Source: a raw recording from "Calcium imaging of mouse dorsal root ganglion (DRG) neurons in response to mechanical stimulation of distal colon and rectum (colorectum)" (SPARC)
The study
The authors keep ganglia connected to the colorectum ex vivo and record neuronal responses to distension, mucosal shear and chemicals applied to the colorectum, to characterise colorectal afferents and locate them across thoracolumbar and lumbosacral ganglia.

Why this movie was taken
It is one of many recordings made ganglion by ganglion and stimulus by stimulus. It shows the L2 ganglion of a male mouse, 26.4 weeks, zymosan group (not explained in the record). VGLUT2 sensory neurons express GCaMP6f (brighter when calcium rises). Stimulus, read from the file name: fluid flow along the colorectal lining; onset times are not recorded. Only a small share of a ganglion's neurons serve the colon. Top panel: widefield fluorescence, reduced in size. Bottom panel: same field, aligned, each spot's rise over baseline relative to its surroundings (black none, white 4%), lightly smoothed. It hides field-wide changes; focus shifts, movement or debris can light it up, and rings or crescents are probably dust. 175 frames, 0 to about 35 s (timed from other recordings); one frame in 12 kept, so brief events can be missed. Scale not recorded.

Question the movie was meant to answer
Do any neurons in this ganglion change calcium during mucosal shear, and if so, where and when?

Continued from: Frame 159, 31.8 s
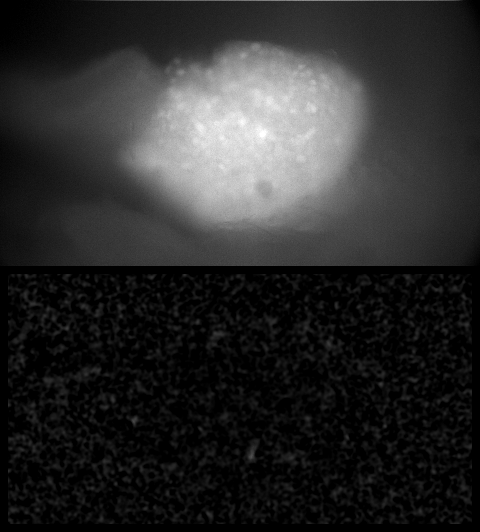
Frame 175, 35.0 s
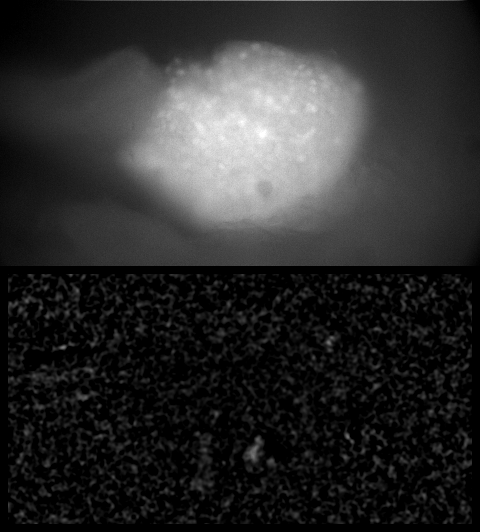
The ganglion ends the recording near rest, with no earlier responder convincingly firing again. At 32.4 s even the dark spot's streak is gone. It returns by 32.8 s and broadens at 35.0 s beside a darkened area while the nerve lights up, so this is again movement.

A faint, soma-sized patch near the lower margin, on the nerve side of the dark spot, emerges at 34.0 s and is clearer at 34.4 s. A deep neuron could be loading weakly with calcium, but by 35.0 s the patch has stretched into a column as the tissue shifts, so displacement is likelier. A speck among the somata toward the far edge appears only in this last, noisier frame and cannot be confirmed.

Overall, four neurons and probably two more raised calcium, at staggered times: five before about 26 s and one alone near 30 s. That scatter could reflect different shear thresholds and adaptation or spontaneous firing; without flow times, this recording cannot attribute it to shear.

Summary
The L2 ganglion houses sensory neurons whose spikes, arriving from endings in the periphery, open calcium channels in the soma and brighten GCaMP6f; pumps and internal stores then clear the calcium. Most somata stayed at rest, and a few loaded at staggered times. The first neuron, toward the far edge, was already raised at 0 s, fell to half by about 3.3 s and was near baseline by 5.5 s. The second, between it and the centre, rose from the start, held a plateau from about 4 to 11 s, then stepped down to baseline by about 21 s. The third, nearer the centre, was active from about 5.2 to 13 s. A broad patch near the lower margin, probably a larger or blurred neuron, flared from about 7.2 to 9.9 s. The fourth, beside the second, began at about 10 s, peaked about 7% above baseline at 11.5 and 13.3 s, and declined through smaller rises near 16.7, 19.5, 21.5 and 24.3 s. A probable sixth cell answered alone at 29-32 s. The tissue shifted throughout.

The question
The movie answers this partly. Four neurons, probably six, change calcium. The frame at 0.0 s shows the first toward the far edge; 11.7 s shows the second and fourth side by side and the third fading nearer the centre; 16.1 s shows the pair still lit; 23.7 s shows the fourth faint; 30.0 s shows the late cell. The signals by the dark spot, the ganglion's corner and the nerve are movement. Whether shear caused the calcium rises cannot be told, because flow times are missing and the first neuron was active from the start. Other L2 recordings from this mouse also show neurons active from the start or at scattered times, so ongoing firing is a real alternative. The fourth cell has the best claim to be colonic: its position also lights up, in waves, in the distension recording of the same layer, while the other five sites stay quiet there. In other work, afferents answering both flow and distension are classed as muscular-mucosal, and those answering flow alone as mucosal (PMC6513768). One frame in 12 was kept, so brief responses could be missed.

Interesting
1. The second and fourth neurons lie side by side and are active together for about 10 s, yet take opposite courses near 11.5 and 19 s. They could share a target region, or be weakly coupled; colonic inflammation increases coupling among satellite glia, and between some neurons, in mouse ganglia (PMC4602093). I am confident of the divergence, unsure of any link. Retrograde tracing from the colon and gap-junction blockers would test these ideas.

2. The fourth neuron's calcium rises again and again, every 1.6-3.7 s, on a falling trend, while the probable fifth flares once for under 3 s. The rises do not follow the tissue shifts, so bursts of spikes are likelier than displacement. This could reflect bursting, gut contractions or pulsing flow. I am confident of the repeats, not the cause. Repeated, timed flow steps with no-flow controls, recorded at the full frame rate, would separate them.

3. The ganglion is displaced repeatedly but irregularly, including after the main responses end, though by only a small fraction of a soma's width. Gut contractions, flow or a pump could tug it; this is a guess. Filming the colon simultaneously, then adding nifedipine to relax its muscle, would test it, checking that neuronal calcium signals survive the drug.

